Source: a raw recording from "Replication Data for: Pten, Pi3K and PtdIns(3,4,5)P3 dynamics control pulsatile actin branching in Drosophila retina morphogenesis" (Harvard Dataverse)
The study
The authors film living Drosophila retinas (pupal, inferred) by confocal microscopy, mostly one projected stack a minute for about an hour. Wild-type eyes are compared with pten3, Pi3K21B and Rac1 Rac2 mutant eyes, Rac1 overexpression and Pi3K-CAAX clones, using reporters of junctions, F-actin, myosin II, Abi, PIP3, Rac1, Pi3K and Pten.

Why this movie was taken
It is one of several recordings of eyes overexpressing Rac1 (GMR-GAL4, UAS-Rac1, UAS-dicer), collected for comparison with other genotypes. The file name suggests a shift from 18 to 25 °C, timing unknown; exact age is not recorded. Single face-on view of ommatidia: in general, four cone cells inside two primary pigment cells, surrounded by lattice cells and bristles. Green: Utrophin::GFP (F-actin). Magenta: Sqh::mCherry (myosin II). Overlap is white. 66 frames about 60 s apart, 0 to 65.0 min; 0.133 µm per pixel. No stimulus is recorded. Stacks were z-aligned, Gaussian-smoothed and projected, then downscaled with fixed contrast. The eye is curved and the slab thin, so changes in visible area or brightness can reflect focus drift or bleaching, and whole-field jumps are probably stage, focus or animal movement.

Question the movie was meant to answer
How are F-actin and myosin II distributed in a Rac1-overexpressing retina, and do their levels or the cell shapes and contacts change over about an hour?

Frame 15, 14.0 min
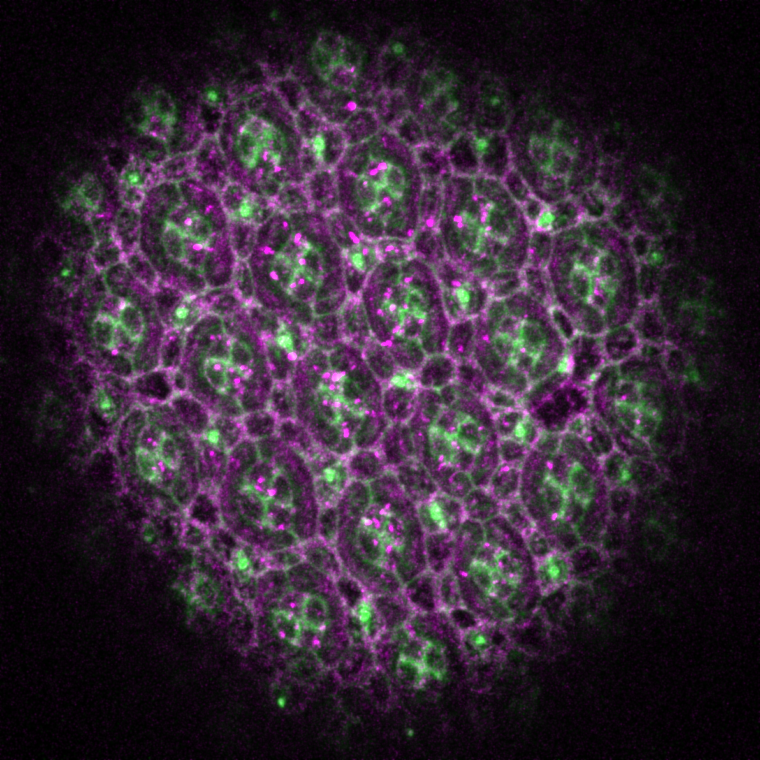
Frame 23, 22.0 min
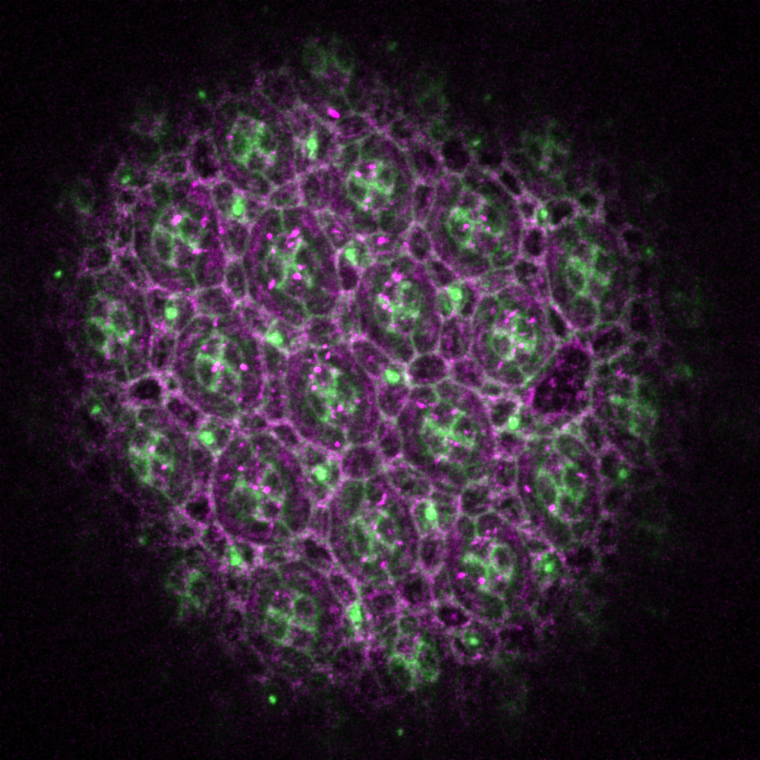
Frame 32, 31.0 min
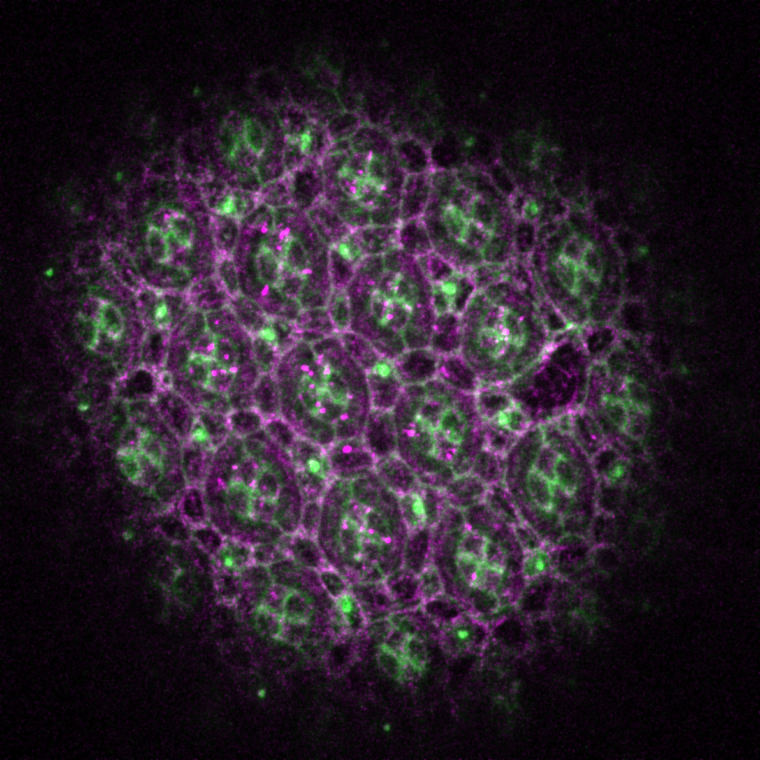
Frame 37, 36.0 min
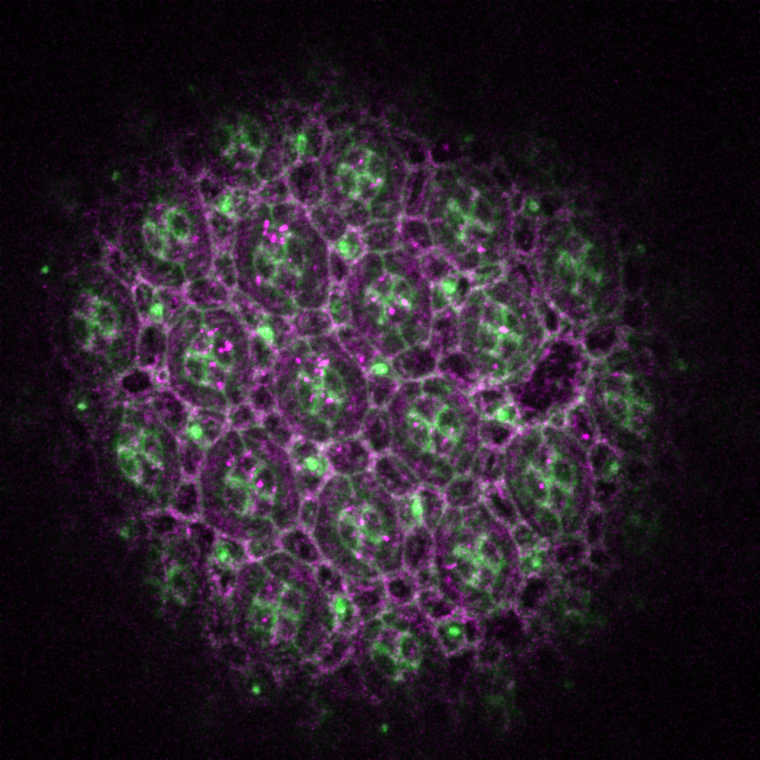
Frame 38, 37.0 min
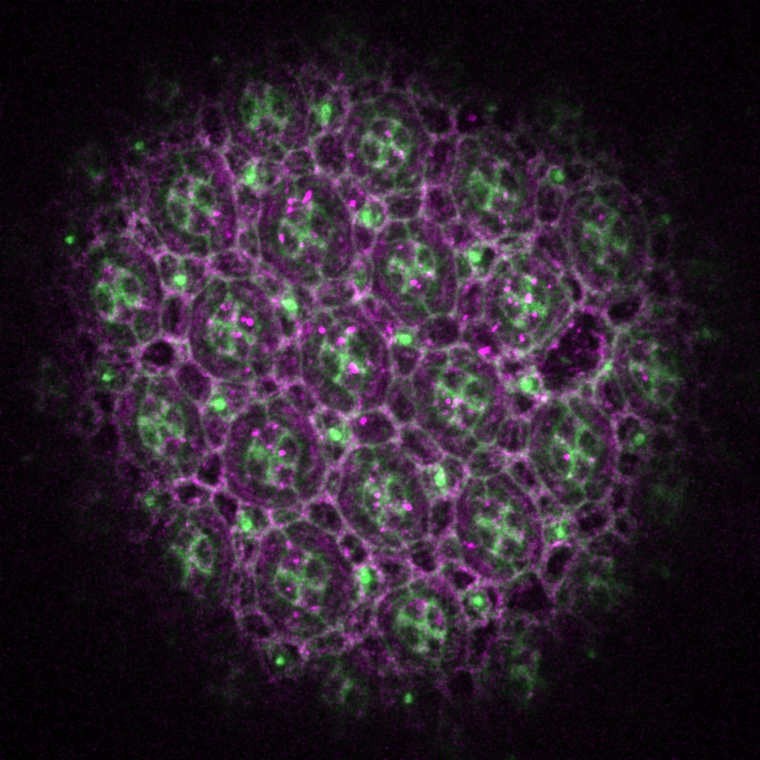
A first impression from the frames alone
One lattice cell takes over the outlines of two neighbours in two abrupt steps, about 37 min apart. Seen: the border with one dark neighbour disappears at 15-16 min and the border with a second at 52-54 min. Each loss takes about one to two minutes and neither border returns. The first area step (about 10 µm²) exceeds the small cell's 5-8 µm² dark area, and the second runs from about 53 to 64 µm². The cell ends above 70 µm², having started near 20. Inference: serial cell-cell fusion fits best, but two junction failures, or two neighbours shrinking below the plane while the large cell spreads, would give the same outlines. The overshoot in the first step suggests the large cell also expanded or was released from tension. Established knowledge: border breakdown with cytoplasmic mixing occurs in wounded pupal epithelium [PMC13597085]. Lattice cells normally change number by death and removal, not by becoming syncytial. Nothing here reports mixing or nuclei.

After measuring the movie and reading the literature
One fly eye cell absorbs its neighbours' outlines
In one fly eye made to overproduce the protein Rac1, a single swelling cell lost its visible boundary with two neighbours, and probably a third, within an hour; this looks like cells fusing, but the film cannot show whether their contents mixed or whether Rac1 was the cause.

Two things first. Fusion could not be tested: the film carries only F-actin and myosin, as a projection, with no membrane, nuclear, cytoplasmic or death marker. And the one other long Rac1 movie did not repeat the event.

Lattice cells fill the space between ommatidia and normally change number by dying and leaving, not by merging (established knowledge). In this eye one lattice cell is already large and dark at the first frame, and grows from about 21 to 82 µm² in an hour.

The first reader's observation holds: 2 clear border losses by this one cell. The border with the upper neighbour opens at frames 14-17; the green barrier falls from 72 to 15 and stays low, while myosin falls more slowly, with a rebound at frame 17. A waist remains for about two minutes, then the outline rounds up. The second neighbour is lost at frames 53-55, barrier 55 to 9. These coincide with area steps of 10 and 12 µm². A probable third loss at frames 59-62, barrier 80 to 14, was not in the first report. It is weaker, because focus is fading and the small cell then loses its distinct dark spot.

Projection could in principle hide a border that tilts or leaves the slab. Against this, both losses are local and lasting, with no frame jump, and two other borders of the same cell survive event 2. But those weaken too, from 58 to about 35, and no control was measured for event 1. The small cells keep their dark area until the border opens, judged by eye.

In wounded pupal notum, border loss followed by rounding was proven to be fusion by cytoplasmic mixing (PMC13597085). Fusion is my leading explanation, at about 40%. Two intact membranes may remain, and the cell also grows between steps; step one exceeds the cell it absorbed. A sick, swelling or ruptured cell is a serious rival, since GMR-driven Rac1 causes JNK-dependent eye cell death (PMC4669691).

The strict scan found nothing in 4 other movies, but it misses event 2 and has fewer usable borders there; six loose hits in wild type and pten3 were not inspected. Large dark regions also occur in pten3. So this is one cell in one eye, and no link to Rac1 can be claimed.

The source paper was not found or read, only the record. If real fusion, it would be a new case of a known kind. The decisive tests are the original z-stacks, then a mosaic cytoplasmic tracer with nuclear and membrane markers.

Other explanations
1. Junction or cortex failure without membrane fusion (about 22%). For: only F-actin and myosin are labelled; the cell relaxes or expands in the same minutes. Against: joint rounding, two or three times, never seen to reverse.
2. A sick cell that swells and ruptures, or a local tear (about 20%). For: large and dark at frame 1; darkens in both channels (green 17 to 11, red 65 to about 34; general fading contributes); Rac1 under GMR causes JNK-dependent eye cell death (PMC4669691). Against: myosin specks and a myosin-rich rim persist. It may coexist with fusion.
3. The neighbour shrinks or drops below the slab while the large cell spreads over it (about 13%). For: only projected apical outlines are seen; excess area in step 1; event 3's small cell loses its distinct dark spot. Against: in events 1 and 2 the small cells keep their dark area until the border opens (by eye).
4. Projection, smoothing, focus or display artefact (about 5% for events 1-2; higher for event 3). For: the raw z-stacks were aligned, smoothed and projected, the eye is curved, and a border tilting or moving out of the slab would vanish; control borders weaken from 58 to 35-36. Against: losses are local and lasting, to 8-15, with no frame jump at the events.

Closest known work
Nearest, PMC13597085 (passages read): wound-induced syncytia in the Drosophila pupal notum. Same: live loss of shared borders, rounding to one outline, serial growth of a cell. Differs: laser wound, notum, junction marker, fusion proven by GFP mixing and nuclei. What is left as new: a similar-looking event in one Rac1-overexpressing retina with no recorded wound, fusion unproven.
PMC479041 (passages read): larval epidermis fuses into a growing syncytium around puncture wounds. Same: one centre recruits neighbours. Differs: wound, larva, fixed, hours to days.
PMC4669691 (passages read): GMR>Rac1 causes JNK-dependent cell death. Same driver and transgene type. Differs: eye discs and adult eyes; no fusion in the passages read.
PMC12848579 (word search only): apical F-actin in pupal eye cells; no mention of cell fusion, syncytium or multinucleate cells was returned.
PMC7655102 (abstract only, not opened): cytoplasm sharing without membrane breach in rectal papillae.

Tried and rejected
A simple dark-region merge counter gave many false merges at looser settings (up to 21 in the main movie and 48 in Rac1 movie 2) and missed event 2; rejected. A stricter scan needed a stable border for about 7 frames, then a path below 0.35 of local mean. Main movie: events 1 and 3; event 2 only at the looser 0.5 setting. Rac1 movie 2: 0 strict, 1 loose, false by eye. Wild type and pten3: 0 strict; 0, 3 and 3 loose hits, not inspected. Fewer dark cell pairs were testable there (932-4,092 pair-frames against 7,872 in the main movie), so the negatives are weak. A large dark component is not unique to this movie: in pten3 the same threshold gives up to 31 µm² (other Rac1 movie 14, wild type 8 and 14, main 44), whatever cell type that is. A check returned no output. Small-cell minima fall towards the large cell's after merging, but optical blur would do the same, so this was not used as proof of mixing.

